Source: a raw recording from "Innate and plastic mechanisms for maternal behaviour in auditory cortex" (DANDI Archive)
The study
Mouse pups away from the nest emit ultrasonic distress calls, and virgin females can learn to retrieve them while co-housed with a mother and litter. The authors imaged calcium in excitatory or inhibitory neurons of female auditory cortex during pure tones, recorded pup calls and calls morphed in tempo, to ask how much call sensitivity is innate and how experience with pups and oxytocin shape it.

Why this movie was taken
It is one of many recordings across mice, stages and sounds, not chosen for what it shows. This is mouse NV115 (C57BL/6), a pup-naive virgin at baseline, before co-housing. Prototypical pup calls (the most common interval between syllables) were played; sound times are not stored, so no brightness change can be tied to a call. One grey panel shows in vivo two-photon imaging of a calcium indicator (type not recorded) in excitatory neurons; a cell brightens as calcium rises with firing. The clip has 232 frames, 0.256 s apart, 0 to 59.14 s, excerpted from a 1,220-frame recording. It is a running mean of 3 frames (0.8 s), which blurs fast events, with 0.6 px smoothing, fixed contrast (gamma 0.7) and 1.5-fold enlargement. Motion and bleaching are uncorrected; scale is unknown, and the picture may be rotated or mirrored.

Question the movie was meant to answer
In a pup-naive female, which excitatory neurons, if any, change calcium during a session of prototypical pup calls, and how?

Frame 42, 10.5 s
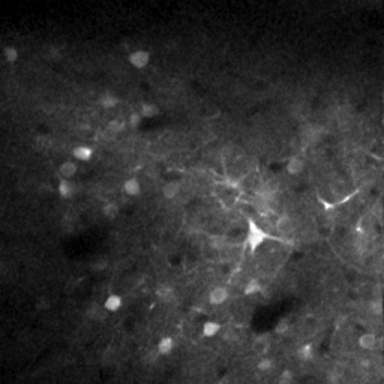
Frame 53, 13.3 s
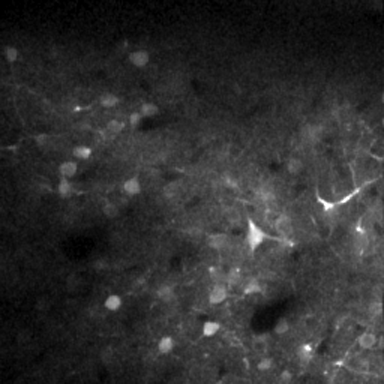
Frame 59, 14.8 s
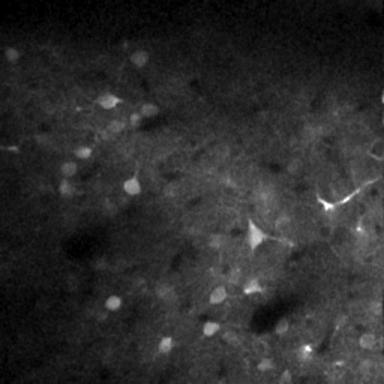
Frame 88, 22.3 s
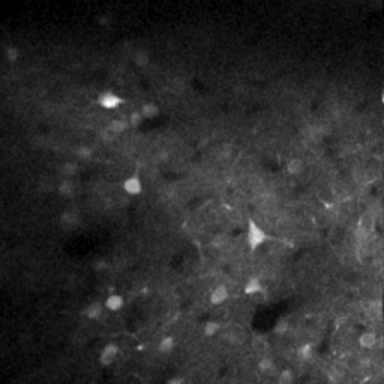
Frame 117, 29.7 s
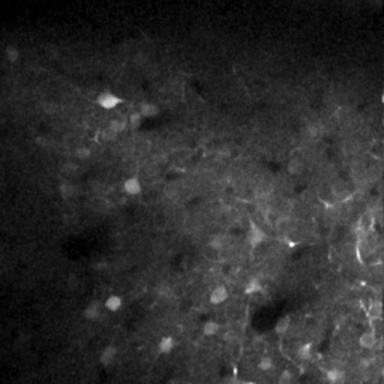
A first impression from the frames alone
The same soma brightens in two patterns: with its wider arbor (about 10.5 and 54.3 s) or with the thick dendrite only (about 17 and 37.6 s). Seen: at 10.5 and 54.3 s a descending dendrite and a brush of fine branches light with the soma. At 16.9 s the soma is near saturation, brighter than in either of those events, yet only the thick dendrite and the spot at its end are conspicuous. At 37.6 s the descending dendrite is again inconspicuous, and the branches above match a neighboring ring soma. Known: how far spikes invade dendrites depends on spike pattern and dendritic inhibition. Inference: this neuron may have events with and without wide dendritic calcium entry. Otherwise the extra branches belong to co-active neighbors, or a small depth change hid them.

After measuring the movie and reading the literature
Apparent dendrites probably belong to another co-active cell
A neuron seemed to switch between lighting up alone and lighting up with extra branches, but in two other recordings of the same spot the main branch lit while the neuron stayed dim and stayed dark while the neuron flashed brightly, so that branch probably belongs to another, overlapping cell.

The first reader saw one angular neuron in auditory cortex brighten in two ways: with a descending dendrite and fine branches, or with its thick dendrite alone. Spikes can invade dendrites to different degrees, so this deserved a test. The decisive one, tracing the branches in a structural stack, cannot be run; unaveraged frames and depth motion are also unavailable. Ownership below is therefore inferred.

The contrast is seen. The descending line rises at 10.5 and 54 s and not at 16.9 s, although the soma rose about equally (line 787, 955, 138). The 37.6 s event is ambiguous (p=0.18; up to 482, p=0.075). Saturation understates the 16.9 s soma, sideways drift is below half a pixel, and a neighbouring cell and vessel shadow stay similar.

The reading as one neuron with two modes is not supported. Two other recordings show the same cells. With events picked by a fixed rule, the line is present in 2 of 6 large soma rises and absent in 4 of 6. Of 11 line events, 7 pass p<0.05 uncorrected; in 4 of those 7 the soma rose by only 139 to 1346 units. Single frames show the beaded process lit beside a dim soma, and the soma's own shape is missing from two of these events (r=0.09, -0.04). The process shows no dependence on the soma in a regression over all three movies (p=0.63), or with the main movie left out (p=0.73).

Some results go the other way. At other4 frame 175 the soma's shape rises with the line (r=0.69), so part of the line could still be its dendrite. The process skirts the soma's left edge, close enough to be attached.

Its best partner is a diffuse body above, at about (264,196), which rises in 6 of 7 significant lines. But 3 of its 10 rises bring no line above 450, 4 of all 11 lines lack it, and one significant line goes with the lower cell instead. I cannot name the owner. The upper brush looks mixed and is less well resolved.

The 3-frame average blurs onset order but cannot light a process without its soma. The single optical section can merge cells at nearby depths, which is the proposed cause. Each excerpt is 59 s, so events are few, and p values are descriptive. This concerns one cell in one mouse.

The nearest opened paper catalogues such spatially mismatched false events; another warns that neighbours' processes pass for local dendritic signals. Nothing new remains beyond one example. The source paper could not be opened.

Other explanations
1. One neuron with and without wide dendritic calcium entry (first reader); about 8%. For: contrast is real; line present in 2 of 6 large soma events; process abuts the soma. Against: lines with the soma near-flat (other6 11, 48, 205) would need independent dendritic events too, rare in published cortical dendrites; no soma dependence in regression.
2. Mixed: part of the line is this cell's dendrite, overlapped by another process; about 9%. For: other4 175 raises the soma footprint (r=0.69) together with the line, with a spindly shape. Against: four large soma events without line.
3. Depth change; about 3%. Against: stable neighbour and vessel shadow, sub-pixel lateral drift. z-motion was not measured.
4. Clipping or display: rejected; clipping understates the soma-only event.
5. Lower cell's ascending dendrite is the line. Contributes: at other4 157 the line (671, p=0.03) rises with the lower cell (10014) and not with the diffuse body. Not sufficient: lower cell flat or falling at main 214 and other4 175.

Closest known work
Nearest opened: PMC8815790 (TUnCaT; passages). Figure 1 shows false transients in a neuron's trace from a dendrite, background or neighbour, recognised by a spatial profile that does not match the cell. Same: overlapping sources mistaken for one cell. Differs: there a soma trace is contaminated; here another source's process is taken for the soma's own dendrite. Left as new: nothing beyond this one example.
PMC6974354 (passages): L5 V1 neurons; about 40% of somatic events attenuate towards the tuft, nearly all tuft events appear in the soma; warns that processes of other labelled neurons can be mistaken for local dendritic signals. Differs: reconstructed, sparsely labelled apical tufts.
PMC6821494 (passages): motor cortex; most dendritic transients coincide with global events, independent ones are rare. Differs: identified, registered dendrites.
PMC9233502 (not opened; abstract): auditory cortex tuft and basal dendrites after fear conditioning.

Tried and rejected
Raw correlation of process and soma (0.45 in main, 0.07 and 0.09 elsewhere): slow trends dominate, so 4-frame changes were used. Hand-picked events: they made the diffuse body look present in 5 of 5 lines; rule-picked events give 6 of 7 significant lines and 7 of 11 in all, so that claim was narrowed. Flank-subtracted trace: noisy (robust SD 210) and gave 434 at other4 87, against the reading; the line filter gave 7 and 103 there. Brush attributed to the ring cell alone: rejected, since ring flashes at other4 86 and other6 93 change the node by -21 and 135. Line attributed wholly to the lower cell: rejected. Footprint match is unreliable at other4 87 (r=0.38), where the ring cell flashed inside the window. Bimodality of the ratio in unaveraged frames: not testable.

